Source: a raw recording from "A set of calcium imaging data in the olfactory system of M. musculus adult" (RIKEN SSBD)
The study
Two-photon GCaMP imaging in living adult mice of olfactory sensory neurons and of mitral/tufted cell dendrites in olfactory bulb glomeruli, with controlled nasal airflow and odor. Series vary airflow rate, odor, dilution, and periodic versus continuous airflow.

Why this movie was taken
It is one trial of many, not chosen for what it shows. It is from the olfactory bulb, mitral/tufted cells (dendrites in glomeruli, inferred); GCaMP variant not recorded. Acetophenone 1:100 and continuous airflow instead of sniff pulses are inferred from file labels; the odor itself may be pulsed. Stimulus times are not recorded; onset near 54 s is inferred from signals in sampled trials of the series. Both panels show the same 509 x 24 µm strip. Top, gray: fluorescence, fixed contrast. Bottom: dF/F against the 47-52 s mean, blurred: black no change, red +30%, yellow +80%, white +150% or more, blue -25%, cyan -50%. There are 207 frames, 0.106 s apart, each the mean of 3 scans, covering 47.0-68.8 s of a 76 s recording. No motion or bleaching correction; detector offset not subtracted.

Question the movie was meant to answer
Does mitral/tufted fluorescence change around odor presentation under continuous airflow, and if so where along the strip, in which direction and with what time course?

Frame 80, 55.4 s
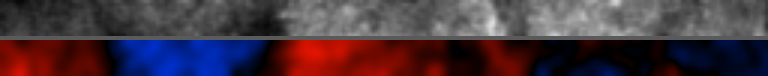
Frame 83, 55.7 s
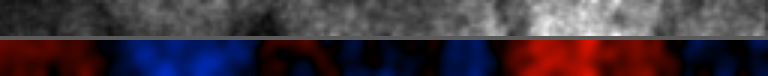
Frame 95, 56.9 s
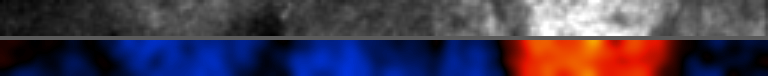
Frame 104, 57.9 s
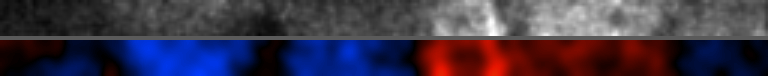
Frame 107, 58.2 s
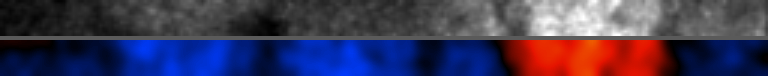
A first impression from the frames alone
Neighbouring putative glomeruli alternate in antiphase at about 1.65 Hz despite inferred continuous airflow. Seen: from about 55.5 to 60.3 s the brightest patch (troughs near +6 to +10%, peaks near +30 to +40%) and the narrow patch (about -10 to +22%) trade places every ~0.6 s, with both moderately active at each handover. No such rhythm is clear before odor-like onset or after 60.8 s. Known: mitral/tufted cells in different glomeruli can prefer different respiratory phases. Inference: continuous airflow alone does not remove the rhythm once these tufts are driven. Residual breathing, pulsed odor with opposite phase preferences, or reciprocal inhibition could each cause it. The first narrow-patch rise falls within ~0.2 s of onset, so the cycle is either set by the odor or unmasked by it.

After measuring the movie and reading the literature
Two neighboring odor-responsive patches flicker in strict alternation
In one recording from a mouse's olfactory bulb, two neighboring patches of nerve-cell branches brightened and dimmed in alternation every 0.6 seconds for ten cycles while an odor seemed to be present, but what sets the beat could not be tested.

What could not be tested comes first. There is no breathing, airflow or valve record, no repeat trial and no inhibition block, so the cause of this rhythm is unknown. Constant airflow is itself inferred from a label.

What is seen is solid. Mitral and tufted cells are the output neurons of the olfactory bulb, and their dendrites gather in glomeruli. In this one trial, from the start of the inferred odor response to about 60.3 s, a narrow patch and the bright patch 86 µm away alternate in 10 of 10 cycles. Narrow peaks meet bright troughs within 10 ms in seven cycles and within 60 ms in the rest. The bright patch swings between about +2 to +9% and +30 to +41%, the narrow one between about -12 to -8% and +9 to +20%. The period is 0.60 s and the phases are 178 degrees apart. Before and after odor, no window of equal length reaches one eighth of these amplitudes.

Processing is an unlikely source. Averaging three scans would leave a fast alias at 20% or less, and cannot give neighbors opposite signs. The excerpt holds pre- and post-odor stretches without the rhythm. Small y motion exists at this period (0.16 px), but the rhythm follows patch brightness, not image edges.

The evidence on mechanism is mixed. For a shared periodic input: the beat is steady while narrow peaks about double, and weak rhythm at other phases appears in the right patch and left gap, unexplained by mixing. The right patch only just exceeds its null, and focus motion could contribute in the gap. Residual fluctuations of the pair correlate positively (+0.39), showing no mutual suppression, on 45 points. Against it: no rhythm outside odor, and none of its own in the strongly driven middle patch. For internal alternation: odor gating, the early dip of the bright patch as the narrow one rises, and its late last peak.

The nearest opened paper proposes rhythmic inhibition of neighboring glomeruli during breathing (PMC3432043). Another found no slow rhythm under continuous clean airflow (PMC3027679), and a third shows cells following 2 Hz odor pulses (PMC9145232). Left as new is the direct view of one alternating pair, present only during odor, under a continuous-airflow label.

So the observation is confirmed, for one pair in one trial. That continuous airflow does not remove the rhythm remains partly supported. The authors could decide by comparing phase with odor onset and valve records across trials. The likely source paper could not be opened, and its Figure 8 or S8 may already plot this trial.

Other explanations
1. Rhythm made in the bulb by mutual inhibition under steady odor, about 25%, untested. For: present only during odor; bright patch first suppressed while narrow is excited; late last bright peak after narrow stops. Against: steady period despite changing amplitude; third-phase rhythm outside the pair; positive residual correlation; in rat, continuous clean airflow gave no slow rhythm (PMC3027679), a test without odor.
2. Two odor streams alternated ('Gua-Acp' in the file name), counted inside the external-input class. For: exact opposition. Against: the label's meaning is a guess; the record lists one odor.
3. Motion, focus or scan artefact, under 3% for the main pair. For: small y motion at 0.6 s over the pair (0.16 px, p 0.003), over the whole strip (0.13 px, p 0.012), and x motion 0.35 px (p 0.03) around the left patch and gap; brightness changes may bias these estimates. Against: in both patches the rhythm follows local brightness (94-99% of its spatial energy) and not image gradients (0-1%), with opposite signs and absent before and after. Focus motion could still contribute to the weak rhythm in the left gap, whose phase varies across the strip (36 to 107 deg).
4. Optical mixing: cannot create opposition; explains the middle patch.
5. Heartbeat alias, under 2%: a source near 7.8 or 11.1 Hz would fold to 1.67 Hz but keep only 20% or 14% of its size after three-scan averaging, and should be present before odor.

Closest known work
Nearest opened: PMC3432043 (opened by passages), rat mitral/tufted intracellular recordings: respiration-synchronized positive and negative slow oscillations, with a proposed scheme in which a strongly driven unit rhythmically inhibits cells of neighboring glomeruli. Same: opposite-sign neighbors, proposed. Differs: single cells in freely breathing rats, no paired imaging; it cites absence of slow patterning during continuous odor. What is left as new: direct view of one neighboring pair alternating for ten cycles, only during the odor response, under a label of continuous airflow.
PMC3027679 (opened by passages), rat: continuous nasal airflow without odor gave no slow rhythm in any of 27 trials.
PMC9145232 (opened by passages), mouse: mitral/tufted cells follow 2 Hz odor pulses under near-constant airflow, modified by GABA block; it cites work on anti-correlated odors. Differs: electrophysiology.
PMC7378796 (opened by passages), mouse: tufted and mitral cells lock to different sniff times, visible with GCaMP6f.
PMC6597857 (opened by passages), mouse: artificial inhalation with phasic excitation and rarer phasic suppression.
PMC8059884 (opened by passages): diverse input latencies across glomeruli.
PMC13330860: only a reference-list passage read; a lead only.
PMC6474342: not in the open collection.

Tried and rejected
Pre-odor rhythm at the same period: not significant in the pair, with added 2-5% sinusoids recovered; across nine uncorrected regions the middle patch reached p 0.039 and the narrow patch 0.054. Post-odor: far-left p 0.042 and right gap p 0.02, uncorrected. Rhythm in the left patch (p 1e-5) and far-left patch (p 0.015) in a check: not accepted, since neither exceeds the matched-window null. Middle-patch rhythm: rejected as mixing. Rhythm in the left and right gaps, omitted from my first draft: kept as measured, left gap unexplained. The first reader named the same rhythm in dark gaps as a refuter; the slanted gap has none, and the other gaps are about a quarter of the pair's amplitude with differing phases. Frequency drift: none in narrow, 0.591 to 0.606 s in bright. First registration and map plots failed and were redone. Gray-panel dF/F as absolute size: rejected. Ten literature searches returned no title or abstract reporting neighboring glomeruli alternating under continuous airflow; this is a limited search.

